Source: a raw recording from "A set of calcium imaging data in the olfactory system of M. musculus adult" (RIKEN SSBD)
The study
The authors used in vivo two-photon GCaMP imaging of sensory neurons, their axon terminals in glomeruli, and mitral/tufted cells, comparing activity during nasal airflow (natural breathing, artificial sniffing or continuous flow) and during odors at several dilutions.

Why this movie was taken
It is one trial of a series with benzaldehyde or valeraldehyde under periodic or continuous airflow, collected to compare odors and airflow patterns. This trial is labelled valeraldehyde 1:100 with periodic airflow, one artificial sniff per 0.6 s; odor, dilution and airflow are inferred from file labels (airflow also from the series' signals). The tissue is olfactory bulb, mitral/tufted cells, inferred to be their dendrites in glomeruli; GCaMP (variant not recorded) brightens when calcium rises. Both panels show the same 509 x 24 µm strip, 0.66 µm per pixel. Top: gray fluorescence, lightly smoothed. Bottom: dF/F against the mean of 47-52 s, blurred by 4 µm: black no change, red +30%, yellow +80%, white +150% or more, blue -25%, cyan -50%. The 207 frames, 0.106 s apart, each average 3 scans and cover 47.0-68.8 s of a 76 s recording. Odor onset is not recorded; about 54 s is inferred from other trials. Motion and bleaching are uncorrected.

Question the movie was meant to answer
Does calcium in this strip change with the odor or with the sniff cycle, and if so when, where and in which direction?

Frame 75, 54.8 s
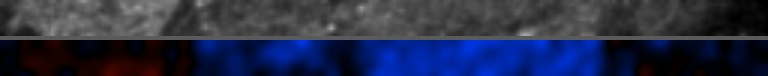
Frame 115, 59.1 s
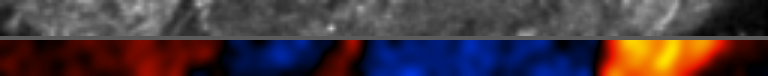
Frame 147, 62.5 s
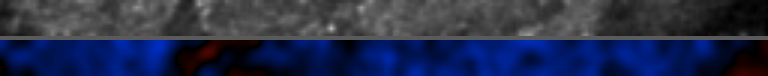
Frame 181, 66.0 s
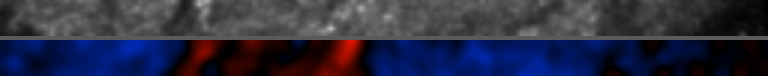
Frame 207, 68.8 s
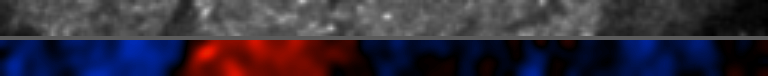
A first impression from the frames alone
Post-odor depression does not scale with the preceding calcium response. The recruited territory exceeds 150% on every odor sniff yet afterward dips only about 10-15% and is close to baseline by the end. The gap-side flank, which had decayed to about 10% before offset, sinks to a similar depth, and its kymograph shows the dip building over 1-2 s and lasting until about 68 s. If depression came from calcium-activated currents in proportion to calcium load, the recruited territory should be more depressed. Inference: sensory adaptation or circuit inhibition that grew during odor could explain both the flank's fading response and its long dip. Bleaching and differing detector offset affect the exact sizes.

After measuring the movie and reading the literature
After-odor dimming is not proportional to the response
When valeraldehyde ended, four of five parts of this mouse olfactory-bulb strip dimmed below resting brightness for several seconds, and the part whose brightness had more than tripled dimmed by about the same fraction as parts that had brightened by about half, so the dimming was not proportional to the response, although parts that had hardly responded did not dim.

The tests that would settle the cause (terminal imaging, blanks, dilutions, more glomeruli) could not be run here, and one test came out partly against the finding: within valeraldehyde, regions that responded more did tend to dip more (rho +0.79 over 10 region-trials).

What is seen is narrower. Mitral and tufted dendrites brighten with valeraldehyde, then four of five regions fall below rest for several seconds. The recruited territory averaged +259% and the flank +53%, yet both lost about a quarter of baseline (-24%, -25%), and the other valeraldehyde trial matched. Dip over rise in absolute units, which needs no offset, is about 0.5 in flank and block and 0.1 in the recruited territory. So dip size is not proportional to response; it rises from none in hardly responding tiles to a plateau. The reader's 10-15% reflects the dF/F panel's unsubtracted offset. In 5 of 5 movies the largest responder did not have the deepest dip, although in valeraldehyde the dips are nearly equal.

A plateau alone would fit a saturating intrinsic current, or simply a limit on how much baseline calcium can be lost. Benzaldehyde argues that own calcium is not the whole cause: in 2 of 2 periodic movies the silent region was suppressed during odor and sank further, to -31%, afterward. The flank, with similar mean response, dipped 25-27% after valeraldehyde and 1-6% or not at all after benzaldehyde, but its peak was higher with valeraldehyde and trial order is confounded. The missing benzaldehyde dip in the recruited territory may be masked by its slow tail.

The adaptation idea fits the flank, which fades strongly only with valeraldehyde. It fails for the recruited territory, which hardly fades yet dips, and across 25 region-trials (rho -0.03). A loss of ongoing drive, with weaker sniff-locked modulation in the dipping regions after valeraldehyde, is my best inference, at about 50%. Origin in sensory neurons or bulb circuits is untested.

Drift, duplicates, clipping and baseline choice do not explain the main-trial result. Regional averaging may level dips, and the excerpt ends before full recovery.

The nearest paper, PMC13066794, reports inverted post-odor activity in mouse M/T glomeruli with mechanism open. What remains is the saturating size relation and the benzaldehyde exception, from five trials in apparently one field. The likely source paper could not be read.

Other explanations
1. Saturating calcium- or activity-driven depression, intrinsic or recurrent, about 25%: fits the valeraldehyde rank relation and plateau. It does not explain the silent-region dip after benzaldehyde. PMC4463813 shows mitral AHP is nonlinear with firing. Strictly proportional form: about 5%.
2. Floor effect, about 40% as a contributor, compatible with any cause: only the baseline calcium signal can be lost, so dips look equal. For: -19 to -27% in 4 of 5 valeraldehyde regions. Against a common floor near -25%: block reaches -0.43 to -0.45 after benzaldehyde. This could by itself flatten the dip-response curve.
3. Masking by odor washout or indicator decay, about 30% as a contributor: benzaldehyde leaves a rebound and long tail in the recruited territory, so its missing dip, and the negative benzaldehyde correlation (rho -0.55), may be artefacts of masking. In valeraldehyde it is -0.25 to -0.27 by offset +1.2 s.
4. Bleaching, focus or motion, about 5%: partial recovery, and the silent region is at or above baseline while neighbors fall. Benzaldehyde movies did shift by up to about 1.1 px, and block structure correlation fell to 0.73 in trial 59, so their values are less secure.
5. Vascular or optical change, about 7% in the flank: the dark gap narrowed (28 to 22-24 px), not widened, but its width threshold depends on flank brightness.
6. Trial order: benzaldehyde files 57-59, valeraldehyde 62-63; flank F0 about 0.40 against 0.32. The between-odor comparison is confounded; the within-trial one is not.

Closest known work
Nearest: PMC13066794 (opened passages; iScience 2026): in mouse M/T glomerular dendrites, post-odor activity is anticorrelated with odor-evoked activity across the population and lasts seconds. Same: after valeraldehyde, excited regions dip and the silent one does not, and dip ranks with response. It leaves mechanism open (adaptation, inhibition, feedback). Left as new: dip size saturates rather than scaling within a strip, and in 2 of 2 periodic benzaldehyde movies a suppressed region sinks further. I saw no per-glomerulus dip-size regression in the passages read.
PMC4585128 (opened passages): habituation after a 30 s odor is uniform whatever the response intensity, and looks peripheral; concerns the next odor response, not resting calcium.
PMC8059884 (opened passages): M/T suppression often accompanies reduced glutamate drive, possibly OSN adaptation; window ends 500 ms after offset.
PMC4463813 (opened passages): mitral AHP in rat slices, nonlinear with firing.
PMC6597857 (opened passages): detecting inhalation-linked suppression depends on baseline activity.
PMC13116878 (opened passages): basal glomerular activity partly driven by airflow.
PMC4219419 (opened passages): tufted cells adapt; no post-odor scaling seen.
PMC5517565 (opened, keyword query found nothing).

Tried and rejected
'Dip is unrelated to response', my first wording, was narrowed: pooled over odors rho is -0.12, but within valeraldehyde it is +0.79. Last-second response gives -0.25, peak +0.03 against the 1-4.6 s dip; no load measure exceeds |0.30| in the pooled set for any of four dip windows. Leaving out the recruited territory, pooled rho is 0.01. Adaptation index as general predictor fails. Extrapolated flank decay predicts +0.12 to +0.15 at offset +3.5 s where about -0.29 to -0.31 is seen. A check's printed column-wise values were cut off and are not used; tiles in a check replace them. Panel decoding assumes a colour map. Averaging: frames are means of 3 scans, lightly smoothed, and regions are averaged over cells and possibly over glomeruli, so dips in some dendrites may be mixed with rises in others; this could level dip sizes but could not create the 5-fold offset-free difference between wide regions. The 47-68.8 s excerpt cuts off recovery, so dip duration was not measured. Two valeraldehyde and three benzaldehyde trials, apparently one field: no animal-level statistics.

